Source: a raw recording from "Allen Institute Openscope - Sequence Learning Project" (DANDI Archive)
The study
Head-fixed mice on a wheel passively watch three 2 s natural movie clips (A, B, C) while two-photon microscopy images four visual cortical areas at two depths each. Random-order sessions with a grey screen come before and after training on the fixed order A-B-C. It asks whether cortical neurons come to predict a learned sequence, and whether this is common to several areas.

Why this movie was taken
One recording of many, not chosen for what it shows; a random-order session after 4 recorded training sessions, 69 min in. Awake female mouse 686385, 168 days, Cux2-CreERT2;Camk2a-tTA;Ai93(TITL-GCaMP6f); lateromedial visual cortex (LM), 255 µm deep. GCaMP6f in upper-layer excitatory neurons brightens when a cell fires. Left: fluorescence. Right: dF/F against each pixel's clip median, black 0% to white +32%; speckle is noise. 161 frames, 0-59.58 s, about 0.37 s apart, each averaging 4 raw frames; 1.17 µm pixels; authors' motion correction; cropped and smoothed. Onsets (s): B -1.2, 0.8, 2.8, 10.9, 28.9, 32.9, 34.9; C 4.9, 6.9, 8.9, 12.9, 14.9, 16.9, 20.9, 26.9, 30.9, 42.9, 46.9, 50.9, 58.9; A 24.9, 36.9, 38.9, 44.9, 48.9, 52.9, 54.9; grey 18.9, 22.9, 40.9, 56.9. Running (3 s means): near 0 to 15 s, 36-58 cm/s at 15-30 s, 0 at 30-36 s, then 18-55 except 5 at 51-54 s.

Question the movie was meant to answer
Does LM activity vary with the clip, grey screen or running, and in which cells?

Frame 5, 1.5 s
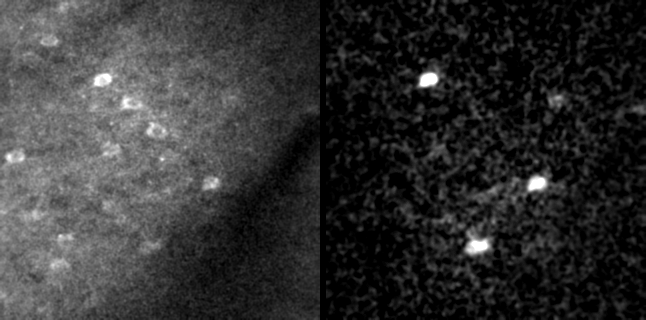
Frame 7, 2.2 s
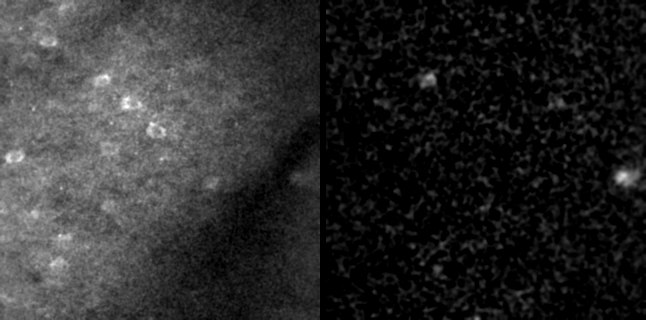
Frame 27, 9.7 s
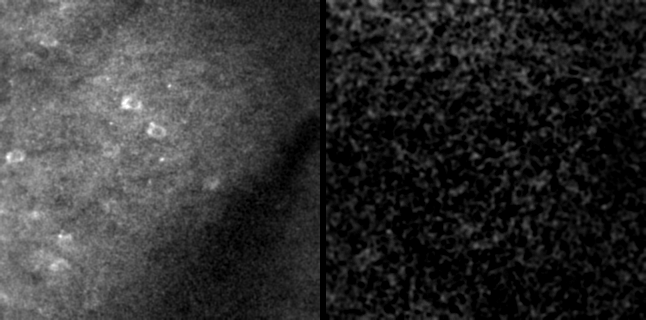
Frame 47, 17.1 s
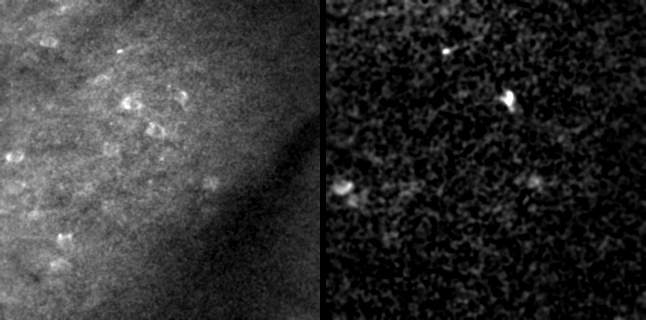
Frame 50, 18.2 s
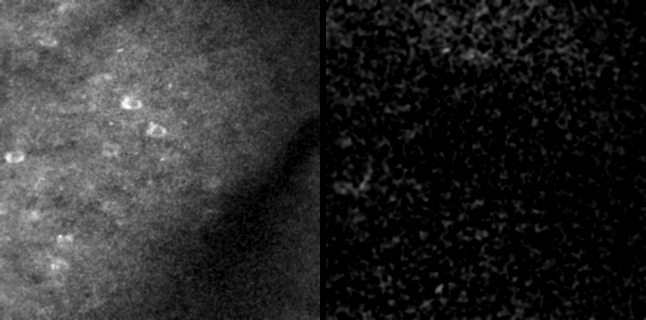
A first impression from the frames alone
Late-B neuron responds to the first B of a run and fades on immediate repeats. Seen: this cell rises 1.4-1.8 s into B at 0.4, 2.6, 12.7, 30.5 and 34.6 s. Sorting passes by the preceding clip, which the notes did not do, accounts for the misses. B passes that follow C (onsets 10.9, 28.9, 32.9) all give a response, and so does the first B seen (onset -1.2, predecessor unknown). The three immediate repeats give a weak rise (onset 0.8) and two failures (2.8, 34.9). Inference: repetition suppression or adaptation outlasting 2 s, specific to one passage of the clip, seen in both still and near-running periods. It would make the cell's apparent unreliability depend on history and not on random gain. There are only seven passes, and a weak patch near the cell at 43.9 s in C may be a counterexample.

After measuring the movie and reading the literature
Late-clip neuron weaker on repeats, probably chance
One neuron in a mouse visual area brightens near the end of movie clip B with very variable strength; its three immediate repeats were the three weakest of seven in the main measurement, but that ordering fails in about two fifths of reasonable re-measurements and other cells show no such effect overall, so chance is the better explanation.

The first reader proposed that a dim neuron in the upper right of this LM field responds to the last part of clip B on the first B of a run and fades on immediate repeats. The decisive test, many B trials sorted by predecessor, cannot be run on this excerpt, and the robustness test I could run went against the claim: first and repeated passes separate fully in only 381 of 648 reasonable re-measurements.

The cell and its timing are real. In the main measurement it peaks late in B at 18.2, 5.3, 7.0 and 9.8 noise SD on the four first passes and 4.3, 3.0 and 2.4 on the three repeats; 22 A, C and grey passes reach at most 2.7, so six of seven B passes stand clear. Event images match one compact soma.

The stronger wording fails. The weakest first and strongest repeat differ by one noise SD. Averaging four raw frames can by itself lower an identical event to 0.56 of its peak, enough to make that margin though not the whole range. The second B also drew an earlier event, so over the whole pass it is about as active as the B at 10.9 s. What preceded the first B is unseen. All late windows fall in or near stillness, so running was not sampled.

Other cells give no pooled support: in 24 clip-locked cell-clip pairs from four movies, repeats were smaller with probability 0.48, against 0.50 +/- 0.06 by shuffling. A 2.5-fold suppression in all of them would have been detected in about 80% of simulations. One result leans the other way: ten pairs from the same mouse's V1 give 0.69, while the main field gives 0.43 and two other mice 0.29 and 0.21. An effect confined to some cells is not excluded.

The same LM field a week earlier gave no late-B response at the matching place in ten of ten passes, all after A. The cell cannot be identified in that plane, so this is weak.

The nearest papers opened report V1 natural-clip responses that are precise in time but variable in gain, and V1 adaptation to recent matching stimuli that is largely gone beyond two seconds. I found no paper from this dataset.

My judgement: seen is a clip-locked, gain-variable late-B response in one cell. Untested is any cause. Chance grouping is more likely than history dependence, which I put at 15% for this cell. Every first B with a known predecessor follows C, so even a real difference could be adaptation to B or facilitation after C.

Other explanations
Stimulus-specific adaptation lasting over 2 s, about 17%. For: order in the main measurement; 9.8 SD at 32.9 s after one intervening C; the lean in same-mouse V1. Against: fragile margin, early event in the second B, no pooled effect in other cells, no grading with time since the previous B onset (4 s 9.8; 8 s 5.3; 18 s 7.0). No test here identifies a mechanism.

Facilitation after C, or an effect of the unexpected C-to-B transition in an A-B-C trained mouse, about 8%. All 3 firsts with a known predecessor follow C and no B follows A or grey, so it cannot be separated from adaptation. The week-earlier A-to-B passes (0 of 10 responses) are weak evidence because the cell cannot be shown to be in that plane.

Global state or gain, about 4%. Other cells are not quiet on the repeats at 0.8 and 2.8 s (3 and 4 of 22 active) but are on the repeat at 34.9 s (0 of 22); firsts have 0-4, and 0 of 22 at 32.9 s where this cell gave 9.8. Pupil and eye position are unavailable.

Artefact as the source of the late-B response itself, about 1%: events match one compact soma, and raw and ring-subtracted values agree. Frame phase as a contributor to the first/repeat margin is plausible and is counted under the best explanation.

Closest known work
Nearest for the repeat idea: PMC10724159 (opened, passages read). Mouse V1 populations respond less to more probable stimuli, natural movie segments included; an immediately preceding matching grating suppresses most, and stimuli beyond 2 s earlier have little influence. Same: suppression by a matching predecessor. Differs: V1, stimuli flashed at 3/s, population averages. What would be left as new is a single LM cell, a 2 s clip and a 2 s interval, and that part is not established here.

Nearest for what is seen: PMC8397750 (opened, passages read). Mouse V1 responses to repeated natural clips are sparse episodes, precise in time but stochastic and variable in gain. Same: time-locked, gain-variable response. Differs: V1, gain studied mainly across weeks, no repeat-versus-first sorting in the passages read.

PMC8295255 (opened, passages read): temporal stability of movie responses rises from V1 to higher rodent areas; adaptation discussed. Differs: not clip repetition in single LM cells.

PMC8397766 (not opened, abstract): movie responses in V1 drift across sessions; relevant to the missing response a week earlier.

PMC10849505 (not opened, abstract): V1 layer 2/3 sequence learning and omission responses; no immediate clip repeats in the abstract.

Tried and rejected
Artefact checks (saturation, duplicates, spatial match, neuropil subtraction): none explains the late-B response.
648 re-measurements: separation in 381.
Frame-phase simulation: averaging alone gives 0.56-1.0 of peak.
Deconvolution at three decay times: the order of late-B sums is mostly kept, though at tau 0.35 the B at 0.8 s (5.5) nearly equals that at 10.9 s (6.1), and the whole-pass difference shrinks or reverses.
Registration to the week-earlier movie (local correlation 0.86): no late-B response in 10 of 10 passes; one 4.4 SD excursion at 21.9 s shows no soma, so cell identity is unproven. The same map found a strongly B-locked cell near (65, 245), so the measure works there.
Repeat effect across clip-locked cells of four random-order movies: none pooled. Most pairs have one to three repeats, and pairs within a movie are not independent.

